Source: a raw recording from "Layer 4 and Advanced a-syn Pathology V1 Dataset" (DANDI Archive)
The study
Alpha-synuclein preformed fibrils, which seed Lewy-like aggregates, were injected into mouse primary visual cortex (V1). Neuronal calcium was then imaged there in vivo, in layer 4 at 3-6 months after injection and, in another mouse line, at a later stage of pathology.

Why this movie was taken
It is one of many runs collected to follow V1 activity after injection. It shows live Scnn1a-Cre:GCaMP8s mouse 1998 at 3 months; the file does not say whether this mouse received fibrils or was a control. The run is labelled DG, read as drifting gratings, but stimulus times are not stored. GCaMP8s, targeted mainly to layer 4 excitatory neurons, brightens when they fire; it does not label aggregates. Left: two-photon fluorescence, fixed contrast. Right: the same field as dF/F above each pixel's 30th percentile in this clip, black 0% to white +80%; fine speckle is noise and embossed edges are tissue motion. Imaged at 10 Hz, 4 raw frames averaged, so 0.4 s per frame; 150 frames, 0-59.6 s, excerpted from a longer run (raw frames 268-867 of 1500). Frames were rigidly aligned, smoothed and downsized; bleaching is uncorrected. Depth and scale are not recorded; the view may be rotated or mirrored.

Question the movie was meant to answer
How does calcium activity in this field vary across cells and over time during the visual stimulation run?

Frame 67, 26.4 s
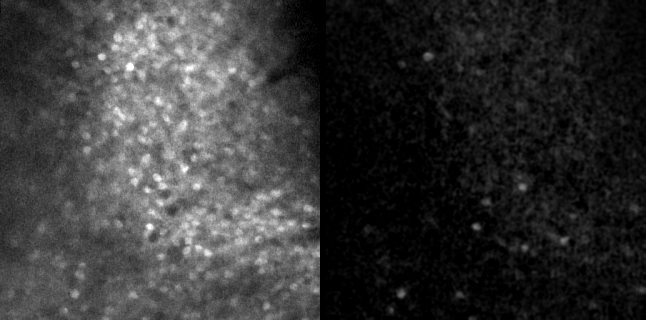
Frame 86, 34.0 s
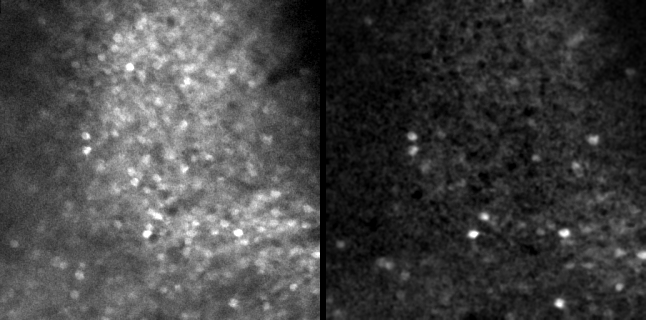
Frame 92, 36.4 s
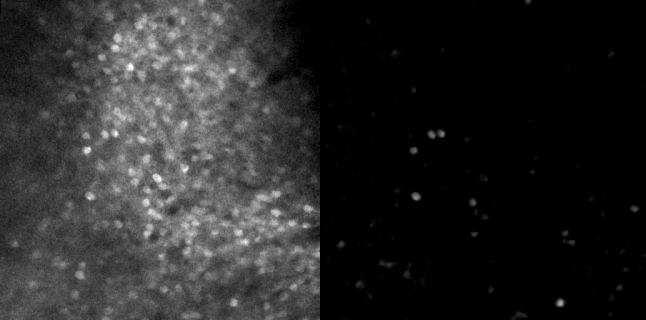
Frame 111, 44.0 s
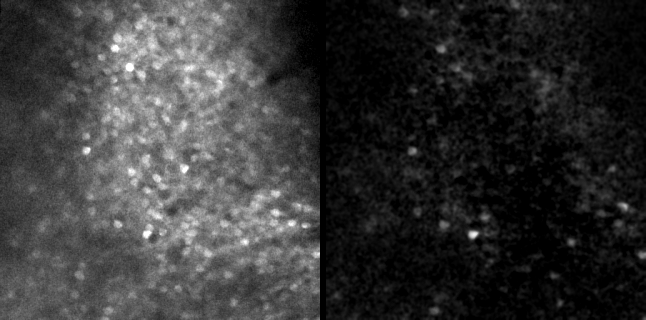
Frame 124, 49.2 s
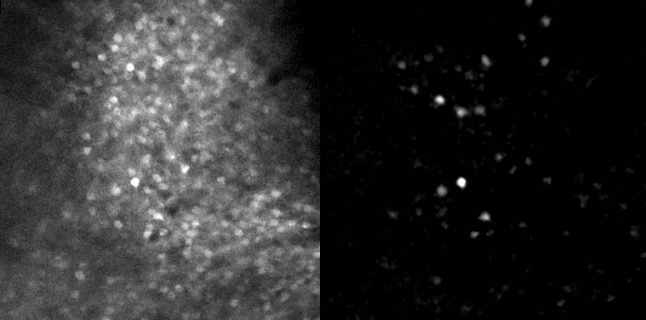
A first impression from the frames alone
Much the same group of neurons appears to fire twice, about 8 s apart (32-34 s and 40-42.4 s). Seen: comparing the sheets, at least six and perhaps eight somata active at 32.0-34.0 s appear at matching positions at 40.8-42.4 s. They include the gap soma, its neighbour, both margin cells and two central or outer cells. Between the two periods the field nearly goes black (36.4-37.2 s) and a partly different set shows (adjacent pair, another margin soma). Other strong cells from 34.0 s, such as a lower-band soma, do not return. This qualifies the notes' picture of continual turnover to new sets. Inference: a repeated grating, reactivation of a recurrent assembly, or one long bout interrupted by a field-wide drop. Focus shifts at 34.8 and 38.8 s bracket the gap, so a return to the same depth could imitate part of the repeat.

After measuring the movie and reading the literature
Some neurons fire again two visual-cycle lengths later
In one mouse visual cortex clip, 6 of 8 named cells clearly lit up twice about 8 s apart (only 13 to 20 of 50 to 73 active cells overall did), and since six recordings share a 4-second rhythm timed from the start of each run, the simplest but untested cause is a regularly repeated visual stimulus.

What is seen: in one clip, 8 of 8 cells named by the first reader dip and rise again about 8 s later by more than four times their noise, after local neuropil subtraction, and 6 of 8 have a detected rise in both periods. They include the soma beside the dark gap, its neighbour, both margin cells and the central cell. Partly different cells, including an adjacent pair and a third margin cell, rise in between at frames 89-91.

'Much the same group' is too strong. Those eight were picked because they return. Among all detected cells, 13 of 50, 16 of 56 or 20 of 73 return, depending on window width, where activity alone predicts 7.8, 11.1 and 15.7 (p = 0.02, 0.04, 0.085), and on a binary scan of all window pairs this one is only at the 93rd percentile. The lower-band soma said not to return does return. Graded rise vectors favour a repeat more: r = 0.44-0.50, beyond circular shifts and the strongest repeat in the clip. That null also removes ordinary synchrony, so it is lenient.

Return to the same depth is unlikely to be the main cause. No cells dim in either period, against 25 and 9 at focus-shift frames 88 and 125, and static tissue barely changes across the gap. But the proposed refutation test is not cleanly passed: similarity stays at 0.40 with two static-tissue components removed, weakens to 0.19 (p = 0.03) with four, and activity-level similarity became negative under a similar regression. These components also carry activity.

Cause is untested because stimulus times are missing. Indirect evidence points to a 4-s stimulus cycle. Same-cell re-firing in six pooled movies peaks at 4.0 s (z = 8.8), significant alone in four of five sister movies. Whole-field phase counted from the start of each run agrees in six of six movies (p = 0.001), and a period scan peaks at 4.0 s. Counted from clip start it scatters, so excerpting or coding did not create it. Averaging four raw frames limits onset timing to 0.4 s and cannot create 8-s repeats.

Against this, the main movie's population rises are not locked to 4 s (p = 0.74), its comb is weak (p = 0.03, best period 2.9 s), and event phases agree across movies only at p = 0.09. Screen light could contribute to the whole-field rhythm. A long arousal bout, or assembly reactivation, remains possible.

The nearest opened paper studies V1 ensembles over repeated gratings, and cell reliability across grating repeats is standard. No paper for this dataset was found, and treatment is unknown, so nothing here bears on synuclein. The useful by-product is the inferred 4-s cycle locked to run start.

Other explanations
1. Stimulus-independent reactivation of an assembly, about 12%. For: graded similarity beats shift nulls; main-movie population rises are not 4-s locked; some cells fire at frames 85-86, off the main groups. Against: a run-locked rhythm makes it unnecessary. Not separable without stimulus times.

2. One long bout or change of state (running, arousal) interrupted by a field-wide drop, about 13%. For: the gap soma, neighbour and lower margin cell stay partly raised or re-fire over frames 77-130; the population matrix changes block near frame 77; 24 cells rise together at frame 78. Against: 8 of 8 named cells dip by more than 4 times noise after neuropil subtraction, with partly different cells rising in between. No behaviour record, so untested.

3. Focus return as the main cause, about 5%. For: similarity falls from 0.44 to 0.19 (p = 0.032) when global fluorescence, focus correlation and four static-tissue components are regressed out; a similar regression of activity levels, not rises, turned similarity from 0.26 to -0.27. These components also carry slow activity trends, so the tests are ambiguous. Against: with two components it stays 0.40; no cells dim in either period, versus 25 and 9 at focus-shift frames 88 and 125; static tissue in the gap matches both periods (0.974, 0.978) as well as they match each other (0.978). No reference stack, so depth itself is untested.

4. Chance overlap of very active cells: contributes, since 7.8-15.7 of the 13-20 returning cells are expected from activity alone.

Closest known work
Nearest: PMC8376248 (opened): mouse V1 layer 2/3 ensembles studied over 50 repeats of a single-orientation 2-s drifting grating with 1-5 s gaps, tested with circular-shift surrogates. Same: co-active groups in V1 calcium imaging under repeated gratings. Differs: layer 2/3, known stimulus times, no synuclein. Left as new: only that a similar repeat is visible in a layer 4 line in this dataset, which is not a new principle.

PMC8397766 (opened): 8 repeats of a 12-orientation drifting grating sequence in mouse V1, with single-cell between-trial reliability. Differs: excitatory cells generally, across weeks, known stimulus.

PMC6971207 (opened): Scnn1a-Cre layer 4 V1 imaging with phase-reversing gratings; cell and neuropil responses. Differs: endoscope, plasticity question.

PMC8643497 (opened): synuclein fibrils and increased synchrony in somatosensory layer 2/3. Differs: area, layer, no visual repeat.

PMC11015011 (abstract only): visually evoked ensembles of activated and inactivated V1 neurons.

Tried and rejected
- Correlating whole activity vectors: dominated by slow decay and a change near frame 77; replaced by rise-only vectors.
- Regressing many focus proxies on activity levels: gave -0.27; repeated with graded proxies on rises (0.44, 0.40, 0.19).
- Main-movie whole-field autocorrelation: no 4-s peak.
- Binary window-pair scan: this pair at the 93rd percentile.
- Comb including short lags: 2.0-s edge peak, likely from the 2-s lag cutoff; rerun with lags of 6 s or more.
- Population event rate locked to 4 s with frame jitter: significant in 2 of 6 movies (p = 0.01, 0.006), not in main (0.74) or in three sisters (0.09, 0.63, 0.50).
- Event-phase agreement across movies: p = 0.09.
- Processing artefact: the rhythm follows run time, not clip frames; no duplicate frames.

